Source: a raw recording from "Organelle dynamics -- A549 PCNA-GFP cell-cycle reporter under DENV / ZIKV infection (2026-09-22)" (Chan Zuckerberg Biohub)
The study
Live A549 human lung adenocarcinoma cells, endogenously tagged with PCNA-GFP, were left uninfected (well C2) or infected with dengue (C3) or Zika virus (C4) at MOI 5, and imaged in 3D on a combined label-free and light-sheet microscope. 70,000 cells were seeded per well.

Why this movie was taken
It is one of 28 fields from the dengue well, part of a collection following organelle and cell-cycle dynamics under infection; it was not chosen for what it shows and may be uneventful. Left panel: PCNA-GFP fluorescence (white), a reporter of DNA replication foci in S phase. Right panel: label-free phase of the same field, one plane. No channel reports which cells are infected. 91 frames, 30 min apart, 3 to 48 h after infection; virus was added before filming began. 0.227 µm per pixel. Fluorescence is a projection that may not span the cells' whole depth, shown with gamma 0.55 and fixed contrast; the brightest parts can saturate. Bleaching, drift and focus are uncorrected. Fields of one well can overlap, so they are not independent replicates.

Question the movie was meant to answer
Over 3 to 48 h after dengue virus was added, do the PCNA-GFP signal, cell-cycle behaviour and appearance of the cells change, and if so when and in which cells?

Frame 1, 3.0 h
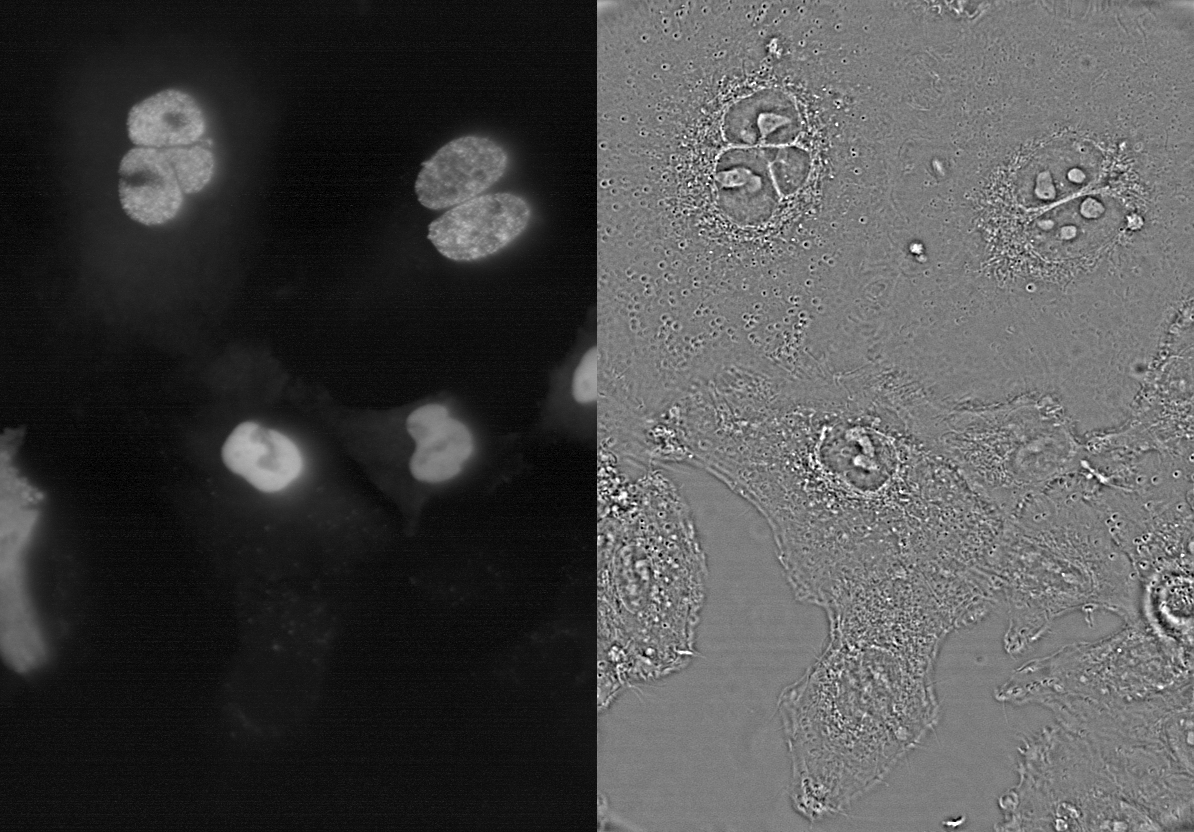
These A549 lung carcinoma cells carry GFP on their own PCNA, the ring-shaped clamp that holds DNA polymerases on the template. In G1 and G2, PCNA is spread through the nucleoplasm; in S phase it gathers at replication sites, with many fine foci early and fewer, coarser ones late. Dengue, an RNA virus, copies its genome on remodelled ER membranes in the cytoplasm, so any effect on PCNA would probably be indirect, through stress, cell-cycle delay or death. The movie tests for that, but nothing marks the infected cells.

At 3 h the cells are unsynchronised. Two very large, flat cells appear to be multinucleate, one with two nuclei and one with three nuclei or lobes pressed together, each cluster ringed by granular organelles. This probably reflects failed division or fusion before filming. PCNA is speckled in both clusters, most coarsely in the pair, which suggests S phase, with partner nuclei in step through their shared cytoplasm. The two smaller nuclei below hold smooth PCNA excluded from nucleoli, fitting G1 or G2. The elongated cell beneath them has almost no nuclear PCNA signal, so expression varies or it is out of cycle. Most cells are spread and attached; at this early stage, nothing can be attributed to dengue.

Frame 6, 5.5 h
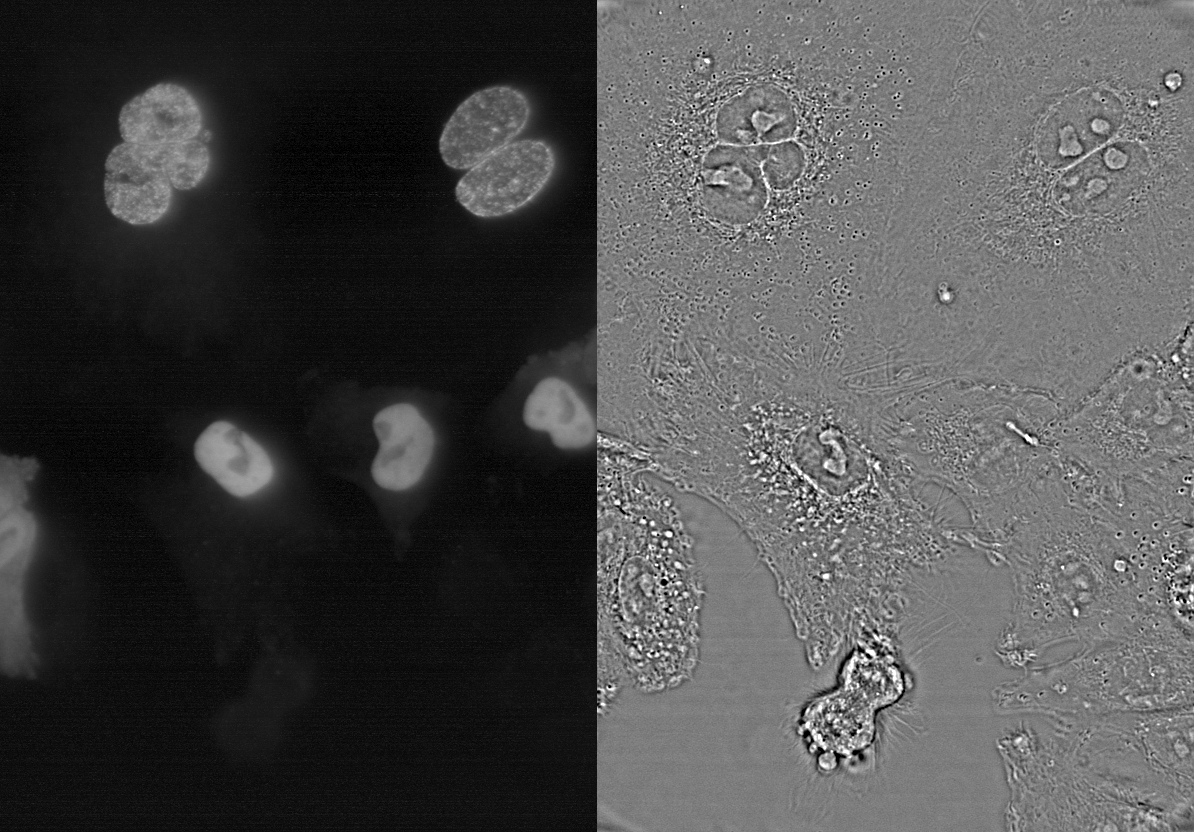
The binucleate cell is moving through S phase. Its PCNA has condensed from dense speckle into more discrete foci plus a nuclear rim, in both nuclei together, as expected when replication shifts from open chromatin to heterochromatin at the envelope in mid S. A few very bright foci in one nucleus peaked around 4 to 4.5 h and then faded, consistent with replication clusters firing and finishing. The trinucleate cell's speckle has also sharpened, supporting S phase there. The smaller nuclei keep smooth PCNA, so they show no S-phase entry.

The elongated, PCNA-poor cell stayed spread until 5.0 h, then by 5.5 h contracted into two blebbing lobes trailing retraction fibres. The similar lobes and narrow waist suggest cytokinesis, but reaching it within 30 minutes would be fast, so apoptotic collapse remains possible. Respreading daughters would decide it, and would mean its dim PCNA reflects low expression, not quiescence. Granules around the central cell's nucleus have become more prominent, perhaps vesicles or lipid droplets; neither change can be tied to dengue.

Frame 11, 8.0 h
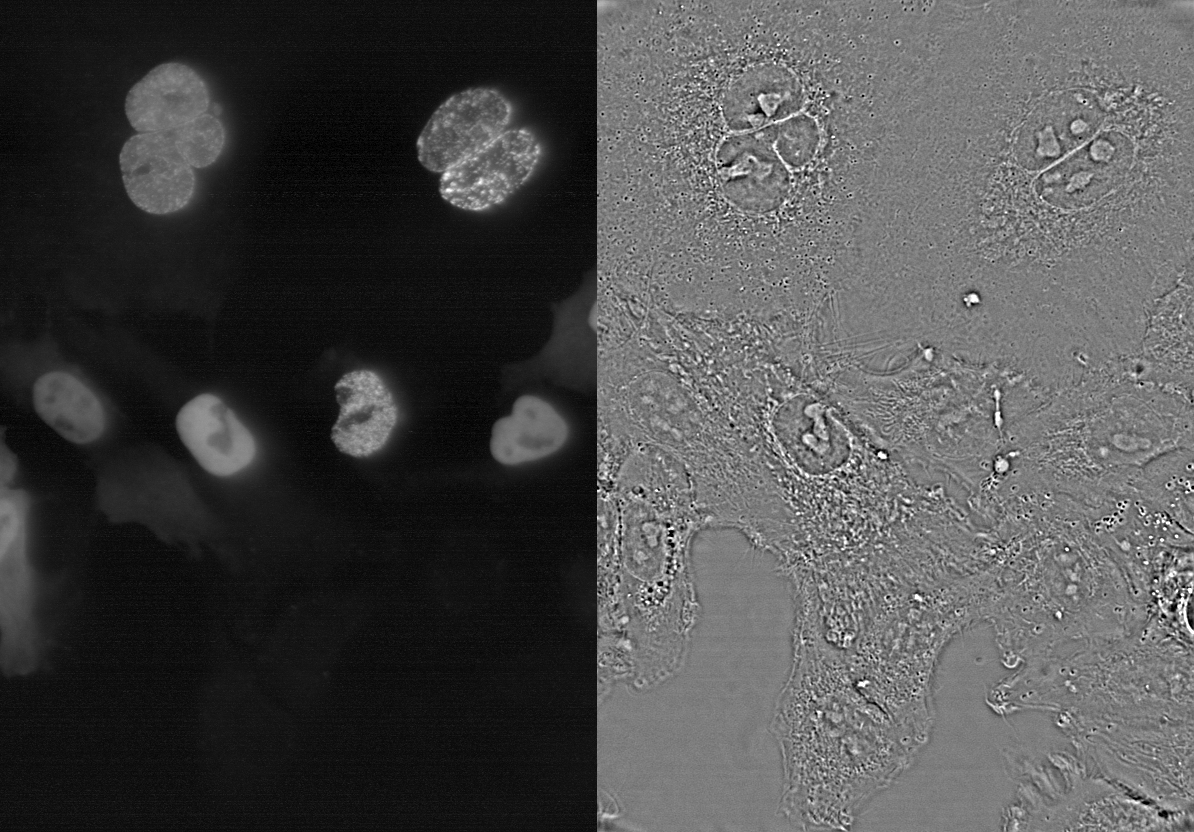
The kidney-shaped nucleus has crossed from G1 into S phase. Its PCNA was smooth at 6.0 h and packed into bright foci by 6.5 h, as expected when clamps load at newly fired origins. By 8.0 h the foci are finer and more even, probably as more origins join in. Its smooth neighbours have not followed, so entry is cell by cell.

The binucleate cell has moved towards late S: its foci have coarsened since 7.0 h, particularly in one nucleus and along the shared boundary, so the partners are no longer strictly in step. The trinucleate cell's speckle faded at 7.0 to 7.5 h but is faintly back at 8.0 h. It may be nearing the end of replication, but brief smoothing is not enough to place it in G2.

The two blebbing lobes respread from 6.0 h into flat, attached cells, which settles the earlier doubt: this was cytokinesis, and the daughters' weak PCNA reflects low expression, not quiescence. Meanwhile a cell with a small oval, smooth PCNA nucleus has crawled in from the left between 7.0 and 8.0 h. Cycling and migration continue here, with no sign of a dengue-induced block.

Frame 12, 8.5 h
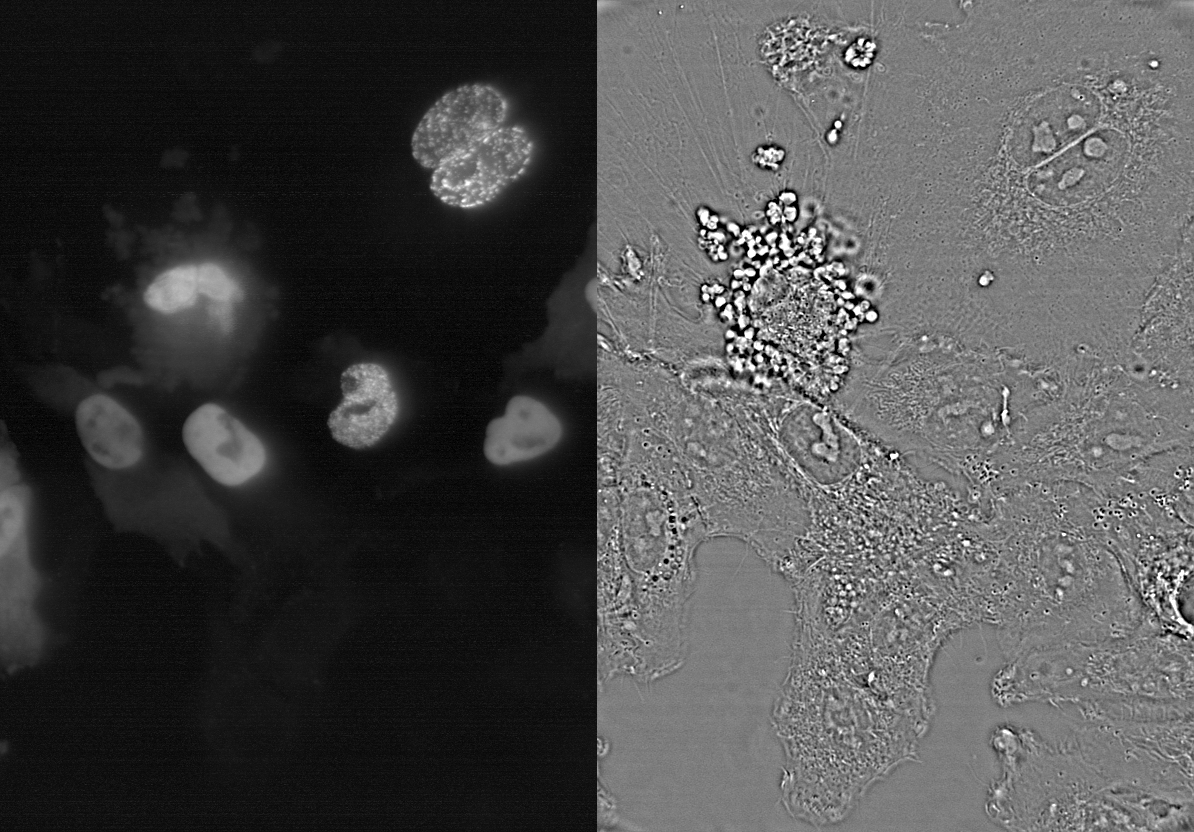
The trinucleate cell has abruptly collapsed, most likely by apoptosis. Within 30 minutes its broad sheet contracted into a heavily blebbing mass, leaving radiating retraction fibres and a stranded granular fragment of cytoplasm. Its nuclei have shrunk, deformed and brightened, probably because the same PCNA is packed into less volume, while weaker signal fills the cell body and blebs. Mitotic rounding is less likely: envelope breakdown should release PCNA throughout the cell, yet most stays in compact nuclei. Respreading would argue against death.

Because fine speckle was still visible in these nuclei at 8.0 h, the cell may have died in S. Dengue is possible, but this is early for virus-driven killing, and polyploid stress or light damage could also explain it.

The binucleate cell continues towards late S, its foci gathering at the nuclear rim and in the interior of one nucleus. The kidney-shaped nucleus is still replicating, and its smooth neighbours remain intact, so the collapse is confined to one cell.

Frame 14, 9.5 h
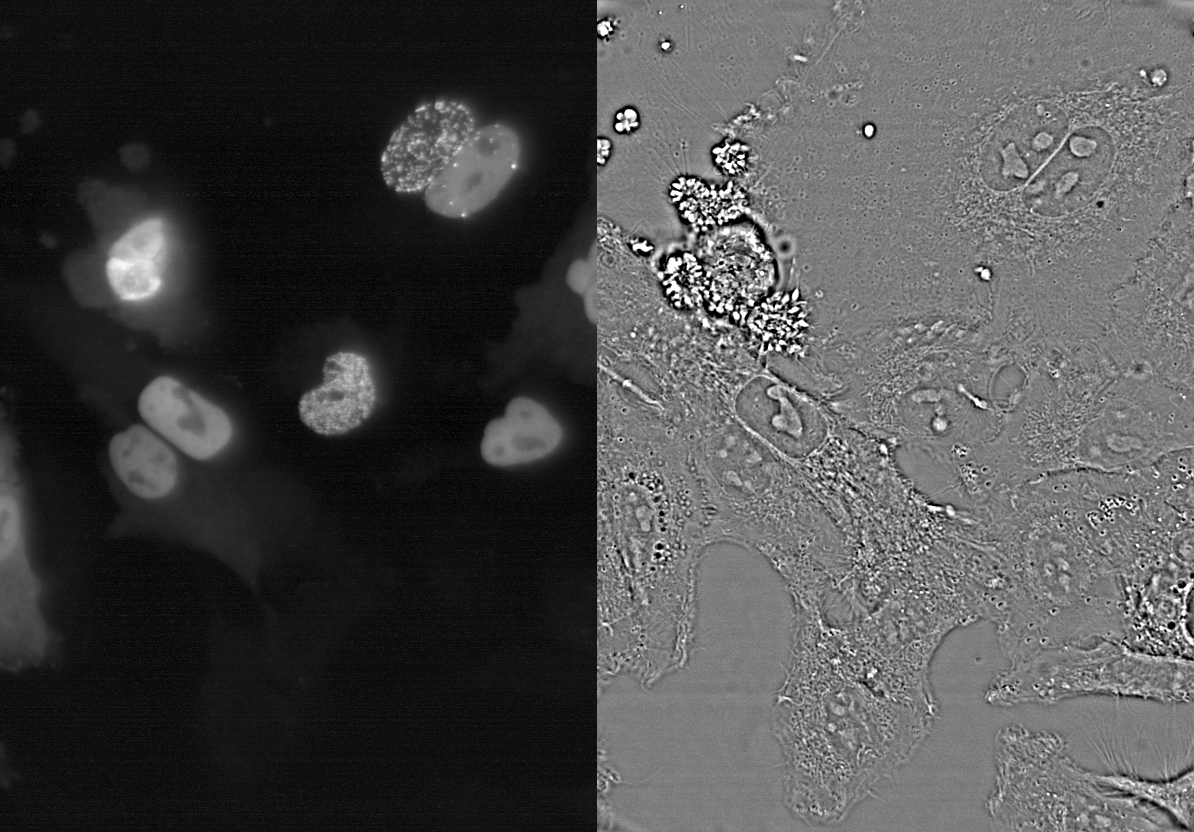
One nucleus of the binucleate cell is finishing S phase while its partner is still replicating. In the finishing nucleus, foci became fewer and stood out over a smoother background by 9.0 h. By 9.5 h only a few remain, mostly at the rim, as expected when clamps are unloaded from completed DNA and return to the nucleoplasm, leaving the last heterochromatin to copy. The partner still holds many bright foci over a darker nucleoplasm, so much of its PCNA remains bound. Since the two probably share a cytoplasm, the lag likely arises inside each nucleus, for instance from differences in origin firing or DNA content.

The collapsed multinucleate cell has not respread. Its body has shrunk further into a compact core with clustered blebs, and its nuclei are smaller and brighter, which strengthens the case for apoptosis. The kidney-shaped nucleus keeps its fine S-phase foci. Two smooth, non-replicating nuclei have moved together, perhaps as their cells shift beside the vacated ground. Replication is being completed here, with no general block evident.

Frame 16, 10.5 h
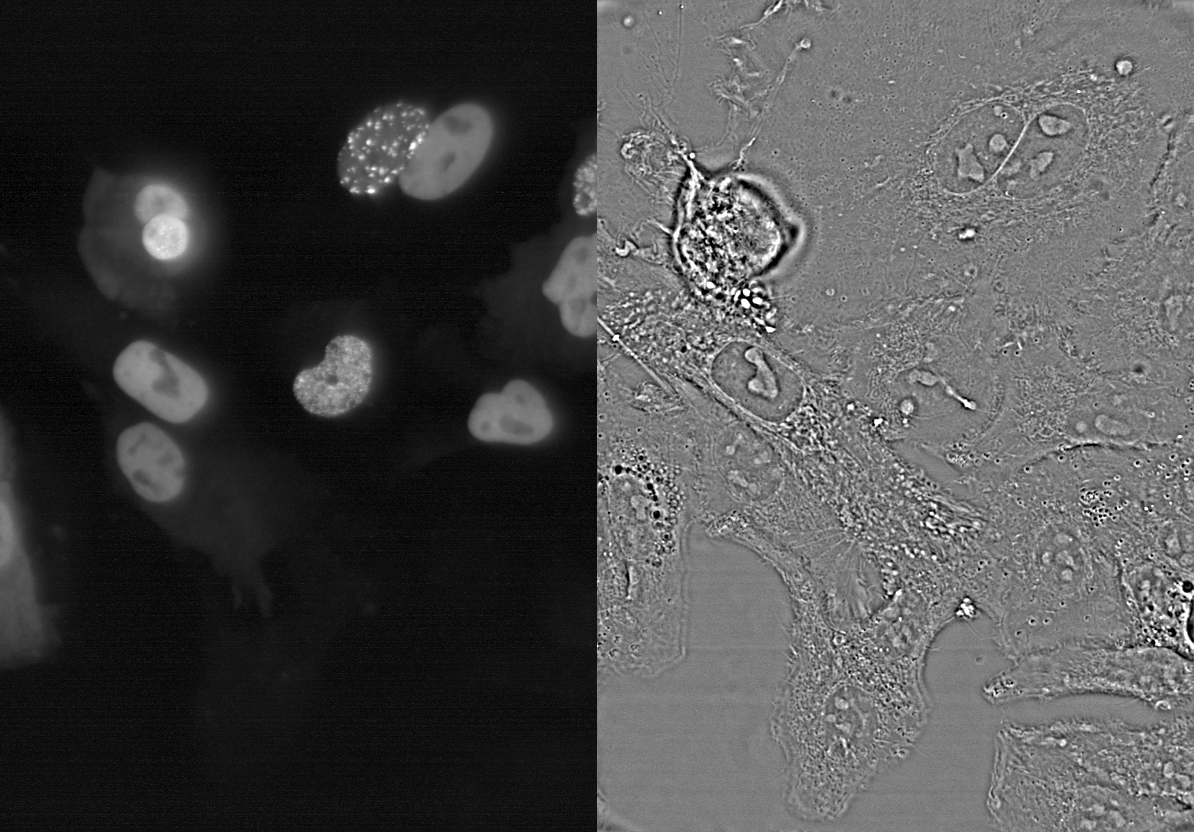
One nucleus of the binucleate cell has finished S phase and entered a G2-like state, while its partner has moved into late S. The last rim foci in the leading nucleus were gone by 10.0 h, and its PCNA stays smooth at 10.5 h, as expected once clamps are unloaded. The lagging nucleus has gone from crowded foci to fewer, well-separated bright ones over a more evenly filled nucleoplasm, so it trails by roughly an hour.

The collapsed cell has lost most of its bleb clusters and become a smoother rounded body. Its nuclei are now compact spheres, with faint PCNA filling the cytoplasm. Blebs may have merged, detached or been drawn back in, so swelling after apoptosis or partial recovery are both possible; the retained PCNA argues against complete lysis, and it has not clearly respread.

The kidney-shaped nucleus is still replicating, about 4 h after entry. At the right edge two more PCNA-bearing nuclei are coming into view: the upper one already holds foci by 10.0 to 10.5 h, so it is in S phase, while the lobed one beneath it is smooth. The two smooth nuclei have separated again, so their earlier contact was transient.

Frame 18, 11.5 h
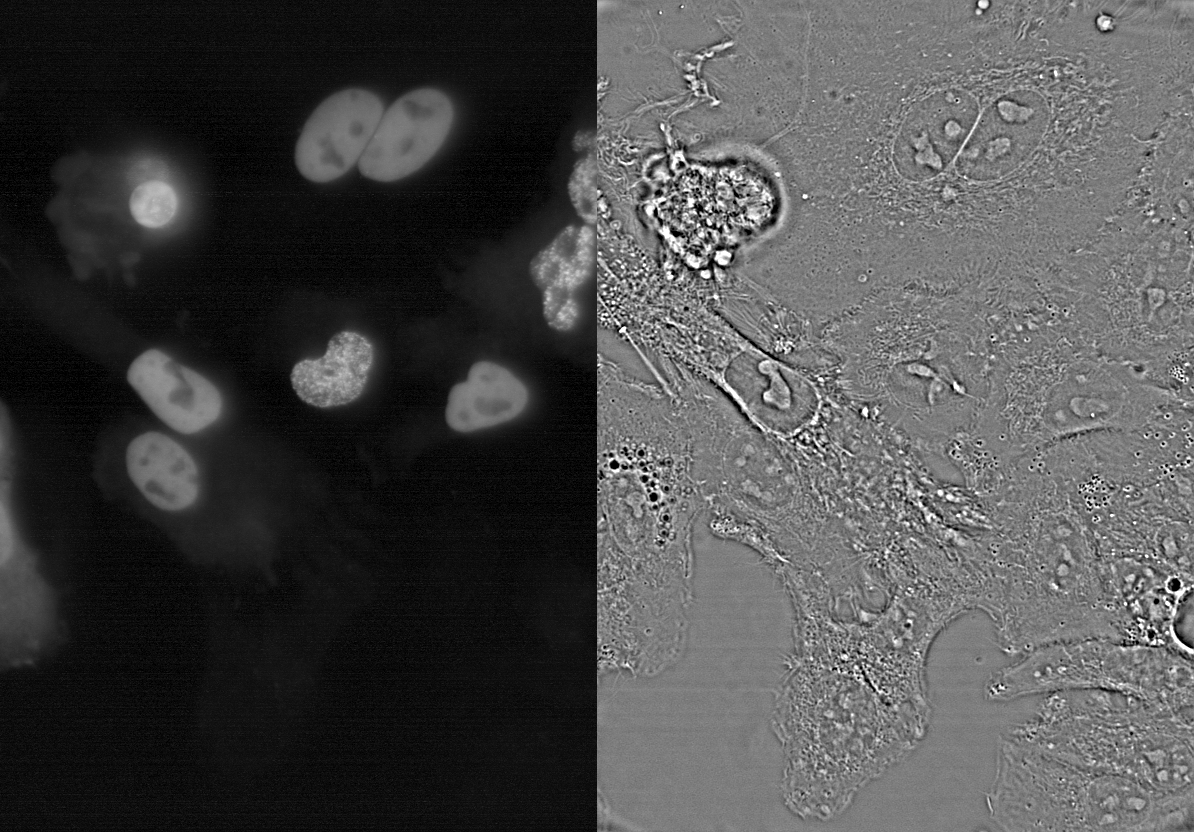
Both nuclei of the binucleate cell have now finished S phase and look G2-like. The lagging nucleus still held many foci at 10.5 h, but by 11.0 h its PCNA was smooth and nearly as bright as its partner's, as expected once clamps are unloaded and return to the nucleoplasm. The lag was therefore about an hour (0.5 to 1.5 h at this sampling). Its remaining sites cleared together, without the sparse-focus stage seen in its partner, though that could have fallen between frames.

The lobed nucleus at the right edge has entered S phase: its PCNA was smooth at 10.5 h, in foci by 11.0 h and still focal at 11.5 h. Another cell thus starts replication over 10 h after infection, beside an upper neighbour that was already focal, while the kidney-shaped nucleus continues.

The collapsed cell is breaking down further, making recovery less likely. Its surface is lumpy again, its faint cytoplasmic PCNA has become ragged, and one of its two visible nuclei has faded sharply since 11.0 h, through leakage or by moving out of focus.

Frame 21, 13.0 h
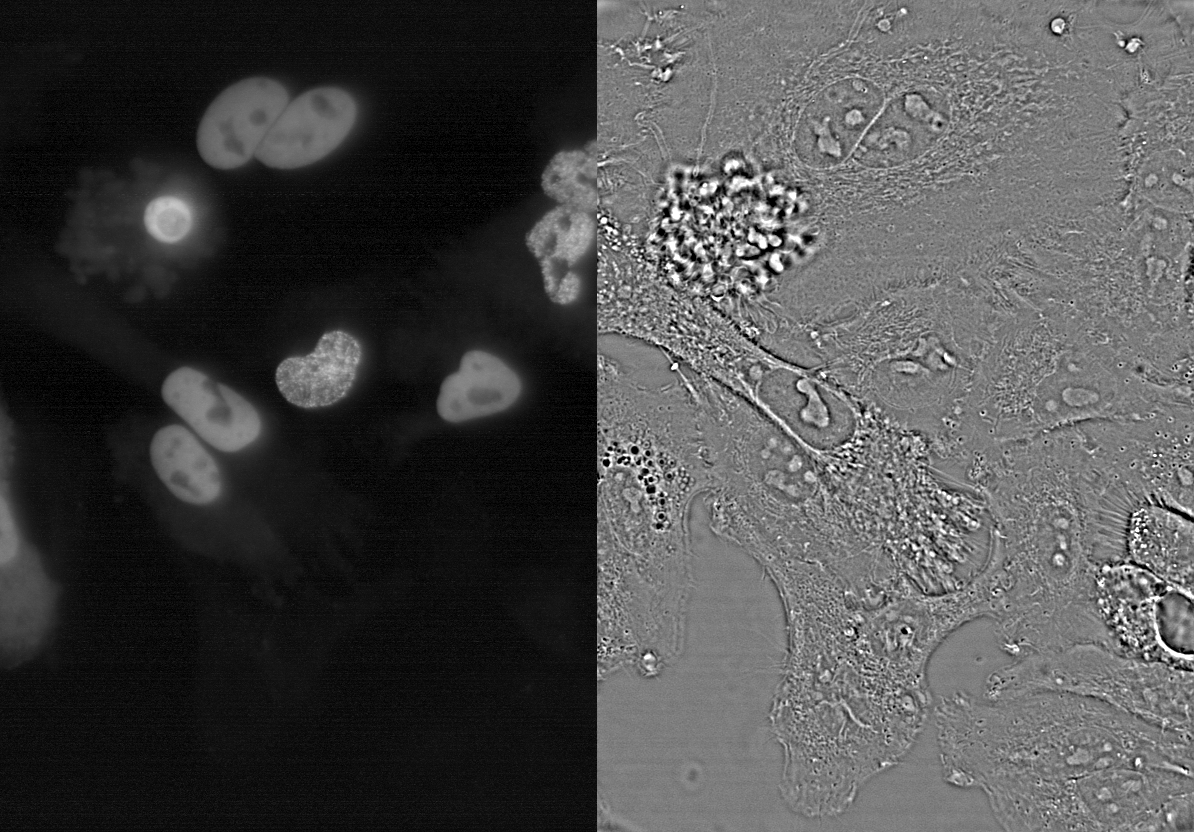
The multinucleate cell is now breaking up as an apoptotic body: by 12.0 h its lumpy core had begun to open into separate blebs, and by 13.0 h it is a loose cluster of them, which makes recovery very unlikely. Its one clearly visible nucleus keeps bright PCNA, now as a ring around a dimmer centre. Chromatin collapsing against the envelope could do this, but PCNA does not report chromatin directly.

The binucleate cell stays G2-like about 2 h after finishing S, with no mitosis yet. Its nuclei have travelled together toward the dying cell while granular organelles stretch out behind, suggesting polarised migration.

The kidney-shaped nucleus is about 6.5 h into S and still has fine, dense foci, while the lobed nucleus also keeps replicating, so infection has not evidently stopped ongoing synthesis.

At the right edge, a PCNA-poor cell beside the vacuolated one contracted between 12.5 and 13.0 h, leaving retraction fibres. Mitotic rounding, detachment and early death all remain possible.

